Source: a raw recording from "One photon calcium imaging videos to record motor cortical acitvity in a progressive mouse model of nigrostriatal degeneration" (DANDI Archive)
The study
The authors image primary motor cortex (M1) repeatedly, at several ages, in freely moving MitoPark mice, which gradually lose nigrostriatal dopamine neurons, and in controls, during a reach-to-grasp task. They ask how motor cortical activity and skilled movement relate to declining striatal dopamine.

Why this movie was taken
It is one of many recordings in the collection, not chosen for its content. Control mouse ncb1818, 18-week age point. Viral CaMKII-GCaMP6f in excitatory neurons (listed as layer 5 intratelencephalic) brightens as calcium rises when a neuron fires. The field is seen from the side through a prism GRIN lens with a head-mounted microscope. Left: fluorescence with out-of-focus glow; any vessels look dark. Right: same field, local dF/F minus its 25 px blur, zeroed at each pixel's 25th percentile, from -0.4% (black) to +5.3% (white); field-wide changes are removed, and vessel edges can show with motion or width changes. Recorded at 20 Hz; each frame averages 7 raw frames (0.35 s), so faster events are blurred. The 59.45 s excerpt comes from within a longer session. Reach times and scale are not given. No motion or bleaching correction was applied here; the picture may be rotated or mirrored.

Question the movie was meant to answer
Which places in the field change in brightness, when, for how long, and are the changes separate or simultaneous?

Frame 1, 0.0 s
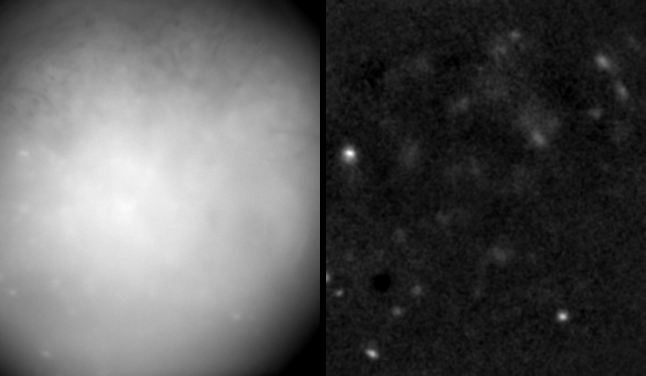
The movie follows excitatory neurons in the primary motor cortex of a freely moving control mouse, whose dopamine neurons should be intact. In motor cortex generally, intratelencephalic cells link cortical areas and project to the striatum (PMC8906739), where dopamine shapes how their input influences movement. When such a cell fires, calcium enters through voltage-gated channels and GCaMP6f brightens within tens to hundreds of milliseconds, then fades over several hundred milliseconds or longer as calcium is cleared. A signal lasting many frames would therefore suggest repeated firing rather than one spike. The excerpt can show which cells are active and whether they act together, but not which reach they serve.

At this moment activity is sparse. A few compact, soma-sized sources stand well above their own baselines, the strongest near one side of the field and two more at the near end, with a fainter pair toward the far corner, while most of the tissue stays near baseline. These are probably single neurons near focus, already calcium-loaded when the excerpt starts, so their onsets are unknown. Fainter, broader patches probably come from out-of-focus cells or neuropil. One round spot sits below its reference level, perhaps a usually active cell now quiet, though motion or local background subtraction could also produce it.

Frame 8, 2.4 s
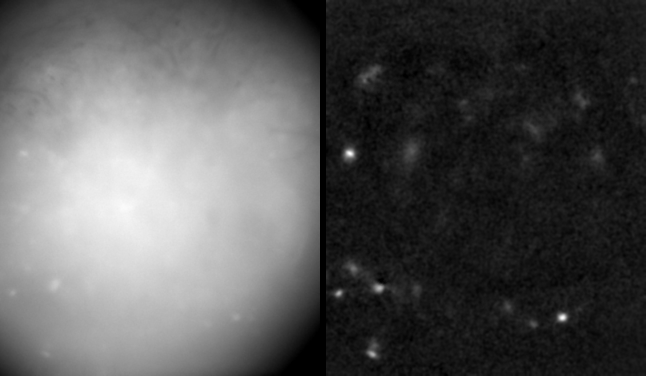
The active set is turning over: some neurons fall quiet as others start, while a few keep firing. At the near-end margin of the dark spot, a compact source emerges from about 1.4 s and is bright by 2.4 s, in raw fluorescence too, while the rest of the spot is only partly filled. The raw glow is now centred slightly nearer that end than it was at 0 s, so two neurons may overlap here, one starting to fire before the other. The rise over about a second probably reflects several spikes adding calcium faster than it is cleared.

Between 0.7 and 1.4 s, a broad patch across the field, a source beside this cell and another next to the lowest bright cell also appear. Their shared timing could reflect common input, but a few coincidences cannot show that. Meanwhile, the pair near the far corner has faded by 1.4 s, and the broad patch near it by 2.4 s, as expected when firing stops and calcium is cleared. The brightest compact cells stay elevated throughout, suggesting repeated firing.

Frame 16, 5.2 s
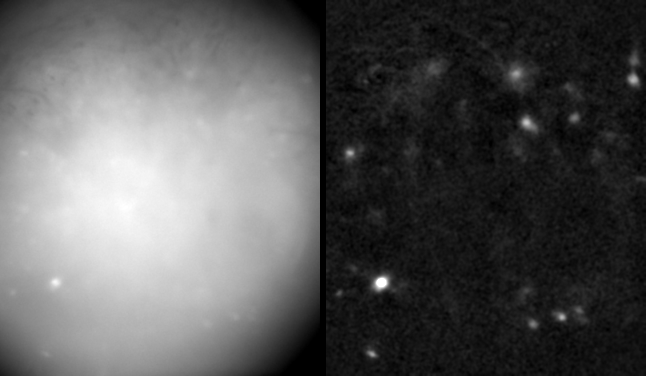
Activity is shifting toward a new set of neurons, with one cell ramping up strongly. The lower cluster's bright source keeps gaining calcium from about 3.5 s and is the strongest by 5.2 s, also standing out in raw fluorescence, probably through continued firing. The last of the dark spot fills by about 3.8 s as the signal's centre shifts into it; since other cells hold position, the second of two overlapping neurons has probably taken over.

At the far end, a broad patch builds from 3.5 s, then compact neurons near it and a pair at the field's edge brighten mostly between 4.2 and 5.2 s. Such clustered onsets could reflect shared drive, perhaps during movement, but faint vessel outlines appear then too, so slight tissue motion may contribute. Meanwhile, the bright cell at the opposite edge fades gradually, suggesting slower firing, and two weak sources in mid-field flash at 3.8 and 4.2 s and dim by 4.9 s, consistent with brief bursts.

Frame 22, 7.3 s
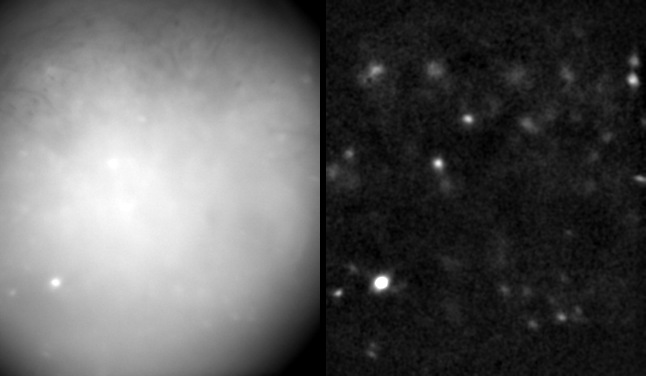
Activity moves into mid-field, where two neurons switch on one after the other. The first appears at about 5.6 s and strengthens until about 7.0 s. The second, which had flashed weakly at 4.2 s, is faint at 6.3 s, jumps by 6.6 s and peaks near 7.0 s, and both become visible in raw fluorescence. The slow rise suggests spikes spread over about a second, whereas the abrupt one suggests a tighter burst. A diffuse patch beside the second cell brightens at 5.9 to 6.3 s, before that cell's main rise, then shrinks. It is therefore probably not just the cell's own glow, but an out-of-focus neuron or local neuropil.

The neurons that started together at the far end now diverge: the pair at the edge stays bright while the broad source and the compact cell below it fade. This argues against one drive sustaining them all. The strongest neuron remains high, consistent with continued firing, though display saturation hides its peak. A mottled far-end patch also brightens and gains a brighter core by 7.3 s, but nearby vessels make motion a possible contributor.

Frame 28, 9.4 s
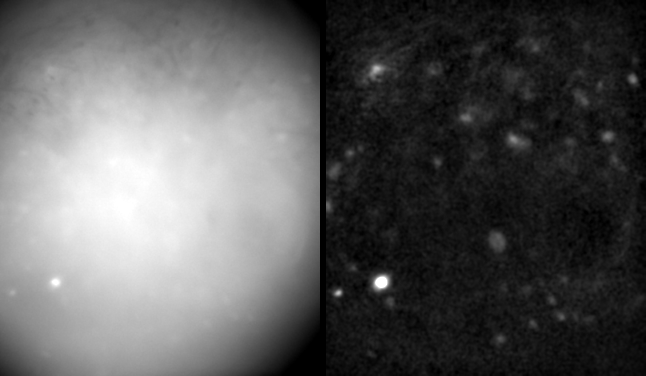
Activity passes on again: the two mid-field neurons wind down while other sources take over. The later, abruptly recruited cell dims steadily and is nearly at baseline by 9.4 s, as expected when a burst ends and calcium is cleared. Its neighbour dips at 8.0 s, partly recovers at 8.4 s, then weakens, perhaps because a few further spikes interrupted its decay. The far-edge pair, which had stayed active together, also separates: one member fades by about 8.4 s while the other declines more slowly.

From about 8.4 s, a source beside the fading diffuse mid-field patch appears while another nearer the edge, which had flashed at 7.0 s, brightens again, and both are bright at 9.4 s. The first is offset from that patch while the strongest neuron holds position, so it is probably a different source rather than a field-wide shift. A broad, smooth oval emerges around 8.0 s and persists, probably an out-of-focus neuron. The strongest neuron remains high. In the mottled far-end patch a compact core peaks at 8.4 s and roughly doubles in raw contrast, so a neuron is probably active there, although streaks around the nearby vessels make its surroundings less trustworthy.

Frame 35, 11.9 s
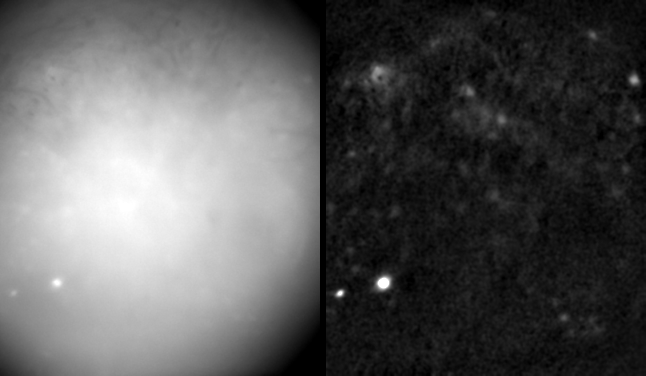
The population grows quieter while a few neurons keep firing. The mid-field and near-edge sources that were bright together also decline together, fading mostly between 9.4 and 10.5 s; shared input is possible, but one paired episode cannot establish it. Scattered far-end sources, clearest at 9.8 to 10.1 s, have mostly dimmed by 10.5 s, and a cell just beyond the strongest neuron flashes at 9.8 s, all consistent with brief firing followed by calcium clearance. The smooth oval lasts longer, then weakens by 11.2 s and is almost gone by 11.9 s, so its activity ends separately.

Against this decline, the remaining far-edge cell recovers from about 10.1 s and stays bright, suggesting renewed firing. The strongest neuron stays high, and its small neighbour at the edge also becomes clearer in raw fluorescence.

From 11.2 s a diffuse mid-field patch spreads, perhaps neuropil or out-of-focus cells, and two compact points stand out beside it at 11.9 s, probably neurons beginning to fire. However, the persistent bright cells have shifted slightly the same way by 11.9 s, so motion may contribute to the patch and to the vessel-mottled far-end signal.

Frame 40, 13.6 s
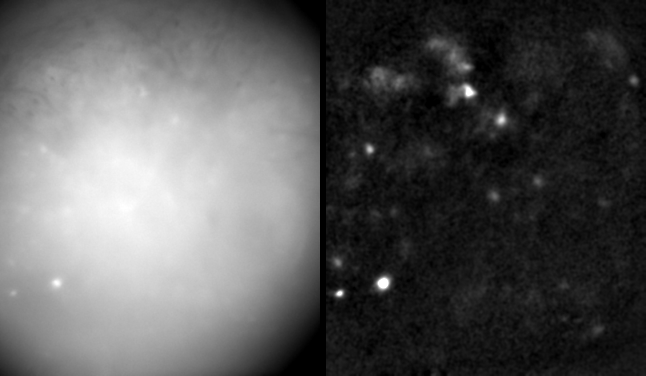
A new group of neurons is being recruited toward the far end, with staggered growth that suggests loosely shared drive rather than one synchronous burst. Two compact cells beside the earlier diffuse patch strengthen from 12.2 s. One climbs almost steadily to 13.6 s, suggesting continued firing, while the other levels off before rising again at 13.6 s, perhaps with renewed spiking. Both become visible in raw fluorescence, as does a third neuron nearer the side, which appears by 12.6 s and keeps gaining calcium. The persistent bright cells barely move, so motion is an unlikely explanation for these rises.

A curved band beyond them joins at 12.9 s and grows, probably overlapping out-of-focus cells or neuropil, though nearby vessels leave its source uncertain. Two weaker mid-field cells emerge by 12.6 s but stay modest. Meanwhile, the far-edge cell fades, so recruitment is not population-wide, while the strongest neuron remains high.

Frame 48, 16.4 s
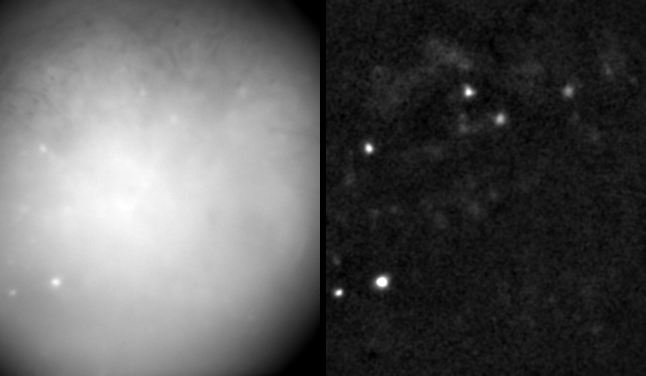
Recruitment at the far end peaks and then subsides, with its members dropping out at different times. One more neuron joins late: it appears by 14.7 s, is strongest at 15.0 to 15.4 s and fades afterward. That suggests a brief burst, and the cell is also faintly visible in raw fluorescence. Two small sources between the established compact cells follow a similar brief course, emerging at 14.0 s and weakening from 15.4 s.

The diffuse glow beside the upper compact cell fades while that cell stays bright, so it probably comes from other cells or neuropil. The curved band lasts longer, then dims mostly between 15.4 and 16.4 s. Over that time both compact cells, the late recruit and the weak mid-field cells also lose calcium signal, perhaps because a shared drive waned. The near-side neuron, which rose with this group and peaks near 15 s, starts to fade slightly later, so it may share part of the group's drive. The strongest neuron still stands out and its small neighbour peaks near 15.7 s, which argues against a field-wide focus loss.

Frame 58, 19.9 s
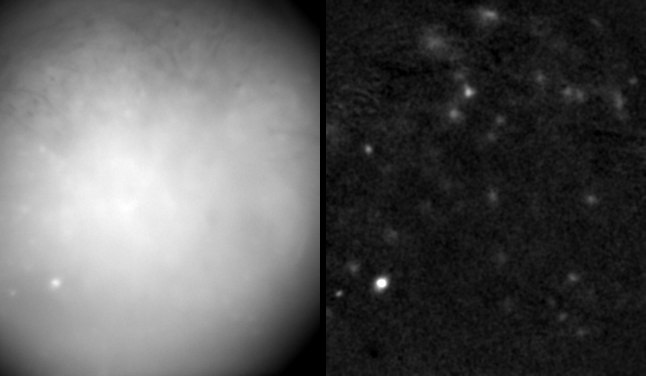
The far-end group winds down and weaker, scattered neurons take over. Both compact far-end cells lose signal gradually from 16.4 to 19.2 s, slow enough to suggest tapering firing rather than one abrupt stop. The near-side neuron and the strongest cell's small neighbour fade over the same period. The strongest neuron still dominates, but its raw glow is slowly declining too, about a quarter below its level near 10 s by 19.9 s, so its firing has probably eased. Between the compact cells, one source brightens by 17.1 s and is nearly gone by 19.2 s, consistent with a brief burst.

Across the field from the strongest neuron, several dim sources emerge around 17.5 to 18.2 s and partly fade by 19.9 s. Their loosely shared timing could reflect common input. A mid-field source lasts from 17.5 to 19.2 s, while two others near the strongest neuron appear at 18.9 and 19.2 s.

By 19.9 s the upper compact cell rebounds, with a neighbouring source and far-end patches, suggesting renewed recruitment. Vessel streaks appear simultaneously, so motion may contribute, especially to the patches.

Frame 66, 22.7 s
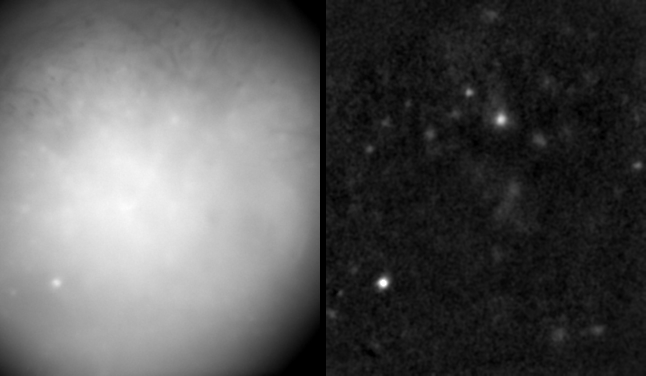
The two compact cells of the earlier far-end group fire again, this time one after the other. The upper cell peaks at about 20.3 to 20.6 s, after the vessel streaks have mostly cleared, so its rebound was probably real firing rather than motion. It then loses calcium gradually through 22.7 s, while most far-end patches and scattered sources fade by 21.0 to 21.3 s.

Its partner closer to mid-field is only weakly active until 22.0 s, but it jumps by 22.4 s, brightens further by 22.7 s and becomes visible in raw fluorescence, suggesting a strong burst. The two had risen together near 12 s, so any shared drive does not always recruit them at the same moment. Two dimmer sources flanking the partner appear by 22.4 s, as does a weak pair across the field from the strongest neuron. Their shared timing could reflect common input.

Before this burst, a diffuse mid-field patch rises at 21.3 to 21.7 s and fades by 22.4 s; a separate patch nearby is clear at 22.7 s. Both are probably neuropil or out-of-focus cells. The strongest neuron still stands out while losing raw fluorescence slowly, and its small neighbour dims further.

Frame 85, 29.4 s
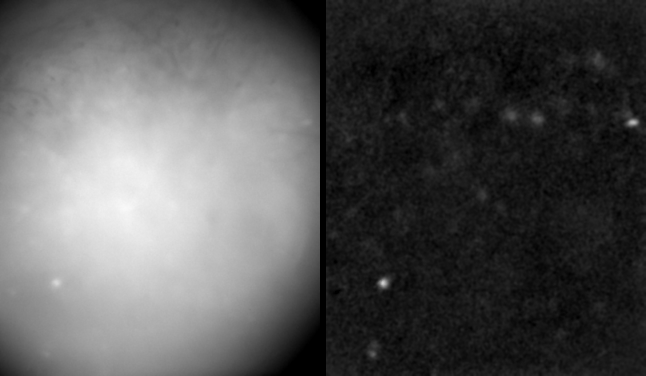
The population quiets to only a few active neurons by 28.3 s, then begins to recruit a small, different set. The burst that ended the last interval was brief: that cell peaks at 23.1 s, has dimmed by 23.8 s, is weak at 24.8 s and is lost by 25.9 s, as expected when firing stops and calcium is cleared. Another neuron, close to the strongest cell on its mid-field side, is bright at 23.8 s in raw fluorescence too, and fades almost as fast. A diffuse far-end patch brightens then as well, probably neuropil or out-of-focus cells. Weaker sources come and go until 27.3 s, and a compact far-end cell flashes at 26.9 s.

The strongest neuron continues its slow, smooth loss of calcium signal, falling to roughly half its peak during this interval, although it still stands out. That is far too slow for clearance after one burst, so it probably reflects tapering firing or unusually slow calcium handling. A close pair beyond it appears by 27.3 s and persists, more weakly at the end. A far-edge neuron flashes at 26.6 s, dims, then fires more strongly and peaks at 29.0 s. By 29.4 s two adjacent mid-field sources strengthen. One lies beside the earlier burst cell but is offset while the strongest neuron holds position, so it is probably a separate cell.

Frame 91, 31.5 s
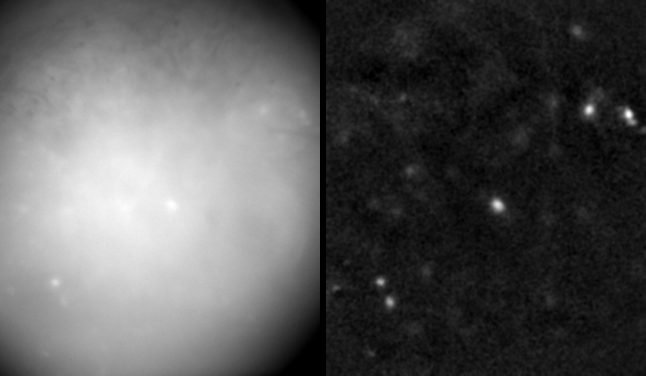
A new group of neurons is recruited in sequence, while the two mid-field sources from the last note prove brief and are nearly gone by 30.1 s. Near the far edge, a compact cell appears at 29.7 s, brightens steeply until 30.4 s and then stays high. A source touching the edge neuron joins at 30.1 s and becomes the brighter of the two by 30.8 s, so at least two cells are probably active there. These sustained signals suggest continued firing.

In mid-field, two neighbours start together but diverge after 30.1 s: one fades, while the other climbs to 31.5 s and stands out in raw fluorescence. They may share an initial input, but only one keeps firing.

The long-dominant neuron keeps losing calcium signal slowly as a cell beside it, the same one that flashed at 9.8 s, switches on at 30.4 s and grows. The dominant cell's raw glow keeps its width and position, which fits one neuron winding down rather than one of two overlapping sources going quiet. The pair beyond it fades.

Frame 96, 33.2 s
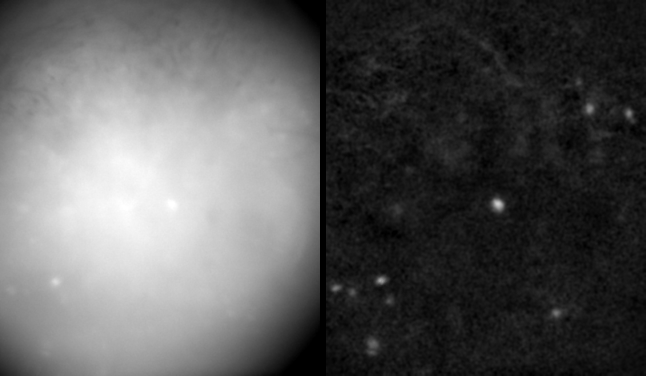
The group recruited in the last interval winds down at different rates. The compact far-edge cell and both members of the touching pair lose calcium signal steadily from 31.8 s to 33.2 s, as does the cell that had switched on beside the long-dominant neuron. Their gradual parallel decline suggests that firing tapered off as calcium was cleared, perhaps because a shared drive waned. The mid-field neuron peaks near 31.8 s but dims only modestly, so it probably keeps firing. The long-dominant neuron also persists, which argues against a general loss of focus.

Activity is meanwhile reappearing elsewhere. Beyond the long-dominant neuron, a close pair strengthens from 32.5 to 32.9 s, probably the same pair that faded earlier. Across the field from it, a compact source is weak at 32.9 s and clear by 33.2 s. At the edge, a source next to the site of the earlier small neighbour, and another between it and the dominant cell, brighten at 33.2 s. The edge source is offset from that neighbour, so it is probably a different cell, but vessel streaks sharpen and the dominant cell's signal shifts slightly then, so motion may contribute to both.

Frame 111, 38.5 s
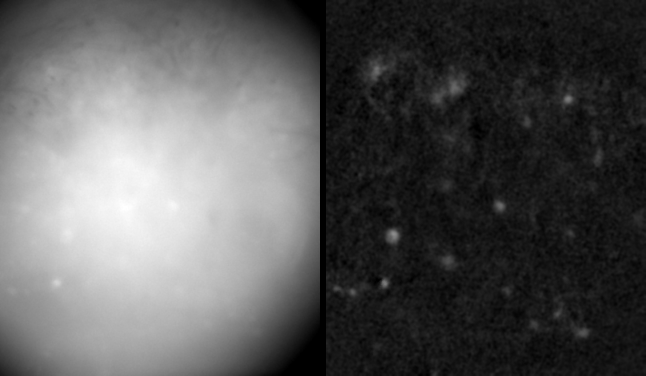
The population first quiets, then recruits a different set of neurons as earlier members taper off. By 35.0 s the far-edge neurons have largely lost their calcium signal. One brightens again with a neighbour at 35.7 s, suggesting renewed firing, and both fade by 38.5 s. The mid-field neuron declines slowly, recovers slightly at 36.0 to 36.4 s, then falls further, too gradual a course for clearance after a single burst, so it probably keeps firing at a falling rate with a brief pickup.

The strongest new response comes from the neuron on the mid-field side of the long-dominant cell that had burst near 23.8 s. It flickers weakly at 35.0 s, is quiet at 36.7 s, then is bright by 37.8 s, in raw fluorescence too, suggesting another concentrated burst. Meanwhile, the source across the field returns with a partner by 36.7 s, and a third joins by 38.5 s, perhaps through shared input.

Far-end patches also brighten by 37.8 s, probably neuropil or out-of-focus cells. At 38.5 s the long-dominant cell shows a bright-dark edge, so slight motion makes its remaining signal a poor guide to firing.

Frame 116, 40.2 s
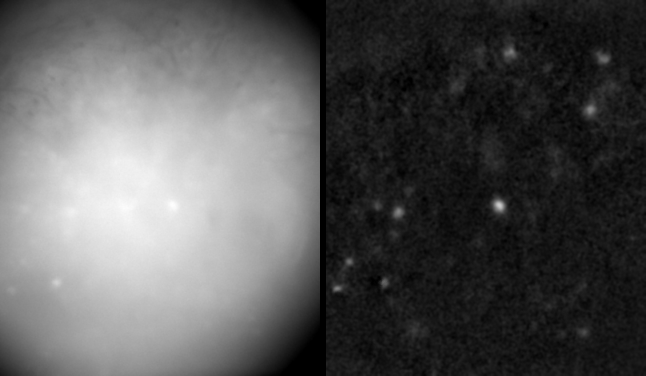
A new set of neurons takes over as the previous one falls silent. The neuron that burst in the last interval loses calcium signal steadily and is almost gone by 39.9 s, consistent with clearance once firing stops, and the mid-field source near it fades too. Beside it, a separate neuron appears at 39.5 s and grows, and is visible in raw fluorescence by 40.2 s.

Three compact far-end sources also emerge around 39.5 s and strengthen together, one of them the compact far-edge cell that fired near 31 s, while the broad patches there dim. The mid-field neuron, which had been tapering, reverses over the same period and becomes the strongest source by 40.2 s, suggesting renewed firing. This clustered timing could reflect shared drive. The tissue is steady while these rises begin, so motion is an unlikely cause.

Across the field, two of the three grouped sources drop out by about 39.5 s while the third stays weakly active, so any shared input did not sustain them equally.

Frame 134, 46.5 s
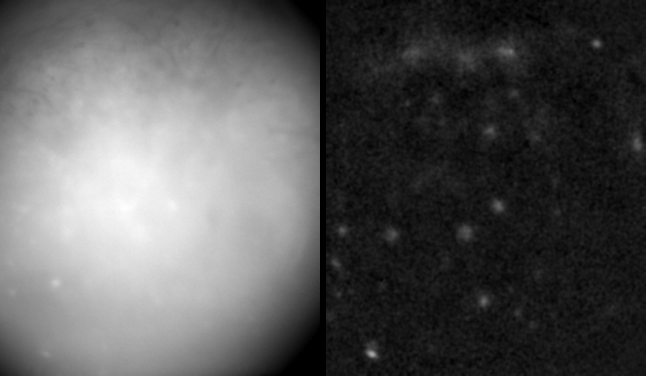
The active set keeps turning over, and the mid-field neuron winds down while others fire in short episodes. This neuron peaks near 40.9 s, then loses calcium signal gradually to 46.5 s. It holds position throughout, and the decline is too slow for one burst, so its firing probably tapers.

The three far-end neurons that rose together now diverge. All weaken by 42.3 s, but one returns and peaks near 44.1 s, which argues against a drive sustaining them equally. Nearby, another cell is bright at 42.3 s and mostly faded by 44.4 s, consistent with a brief burst, while a further far-end cell fires weakly at 42.0 s and more strongly near 45.8 s. The neuron that burst near 38 s is active again from 42.7 s, and two mid-field neighbours brighten together at 43.4 to 44.1 s.

By 46.5 s several scattered compact sources have appeared, including one beside the mid-field neuron, perhaps through shared input. A near-end neuron, active on and off since 42.3 s, is bright again and visible in raw fluorescence. Broad far-end patches are probably neuropil or out-of-focus cells. The long-dominant cell no longer exceeds its reference level, but its raw glow is still about three times its contrast at 0 s; the reference partly reflects its own long active period, so this marks continued slow decline rather than proven silence.

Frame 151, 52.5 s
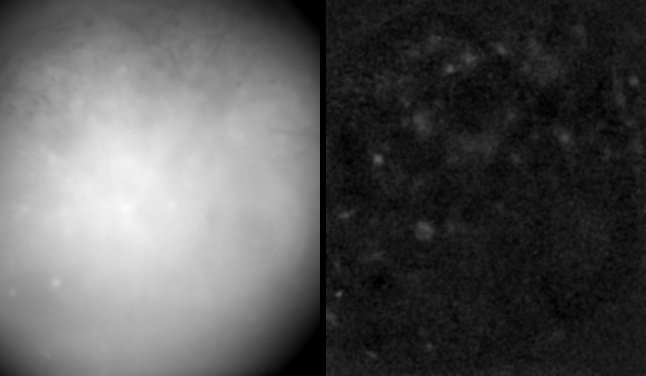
The population becomes sparser, with most activity confined to brief episodes and one longer far-end response. Most of the scattered sources fade by 47.6 s, while the near-end neuron dims more gradually to 49.7 s, as expected when firing slows and calcium is cleared. The mid-field neuron finishes its long decline, nearly lost by 51.4 s.

At the far end, a compact source emerges from a broad patch, peaks near 48.6 s and remains visible through 51.4 s, suggesting sustained firing, so at least part of that patch is probably a neuron. By 51.4 s a neighbour outshines it, but both fade by 52.5 s, shortly after another far-end cell, also active near 26.9 s, flashes at 51.8 s.

Three mid-field sources brighten around 50.4 s, then mostly weaken. A round source, probably a slightly defocused neuron, is rising by 50.8 s, peaks at 51.4 s and is already dimming at 52.5 s. These overlapping but staggered episodes suggest loosely timed recruitment rather than one common burst.

The long-dominant cell's site falls below reference from 49.7 s, yet its raw glow stays well above its level at 0 s, so it has not returned to its initial state. Slight motion at 47.6 s also warrants caution.

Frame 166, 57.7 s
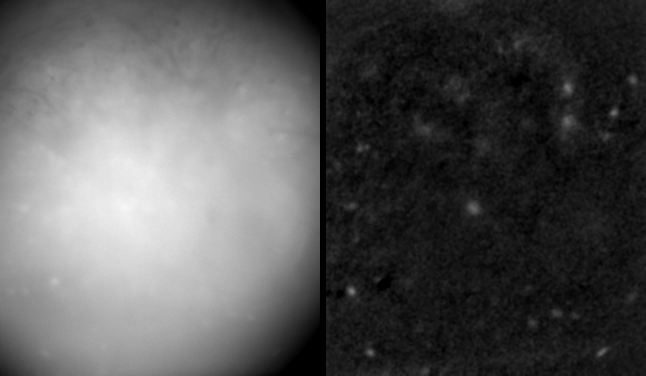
Activity keeps passing between small groups of neurons, with one response lasting several seconds among shorter ones. The round source from the last note is almost gone by 54.2 s. Nearer the far end, a diffuse patch develops a compact core, strongest around 55.3 to 56.0 s and much weaker by 57.7 s, probably a neuron firing repeatedly within glow from neuropil or deeper cells. A far-edge neuron brightens by 54.2 s and stays high to 56.7 s before dimming.

A far-end cell active at 54.2 s fades by 56.7 s, then returns by 57.7 s alongside a neighbour that was only a diffuse glow a second earlier. Their joint rise could reflect shared input, although the first episode was not shared. A mid-field cell also appears after 56.7 s, consistent with a rapid burst.

At the near end, one small source peaks at about 53.9 s, fades almost to baseline by 57.4 s and starts again at 57.7 s, whereas a second stays bright from 54.6 s, suggesting continued firing in that one only. A near-side cell is active around 55.6 to 57.0 s. The long-dominant cell stays below reference, though its raw glow is still above its level at 0 s, while a separate source near it brightens. Vessel streaks at 54.2 to 55.3 s make the mottled far-end signal doubtful.

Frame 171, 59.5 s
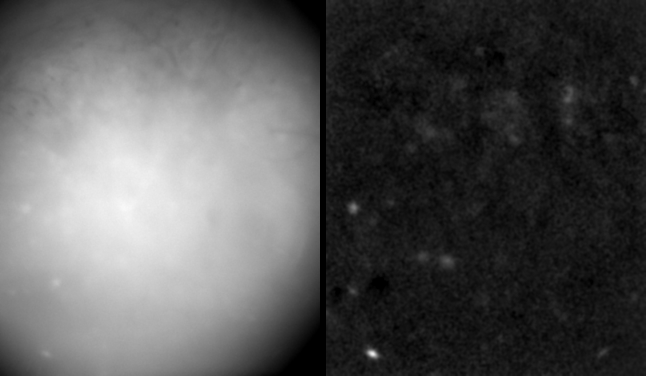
Activity moves again at the end of the excerpt: earlier responders lose calcium while a few other neurons switch on. One of the two small near-end cells strengthens by 58.4 s and stays bright, in raw fluorescence too, suggesting renewed, sustained firing; the other dims. The mid-field cell fades steadily from 58.1 s and is lost by 59.5 s, which supports a brief burst followed by clearance. The far-end pair that rose together also declines together, more slowly, so shared input remains possible. A source between that pair and mid-field is active only from about 58.4 to 59.1 s, then gives way to a diffuse patch, probably neuropil or out-of-focus cells.

The near-side cell active around 56.7 s, which had since faded, jumps again by 59.1 s. Two mid-field neighbours appear together at 59.5 s, at the sites that also brightened together near 43.4 s, so they may share an input, although each has also been active alone. The long-dominant cell stays below reference but more than twice its raw contrast at 0 s. Overall, the excerpt shows mostly staggered activity in small, changing groups, with no link to reaching testable here.

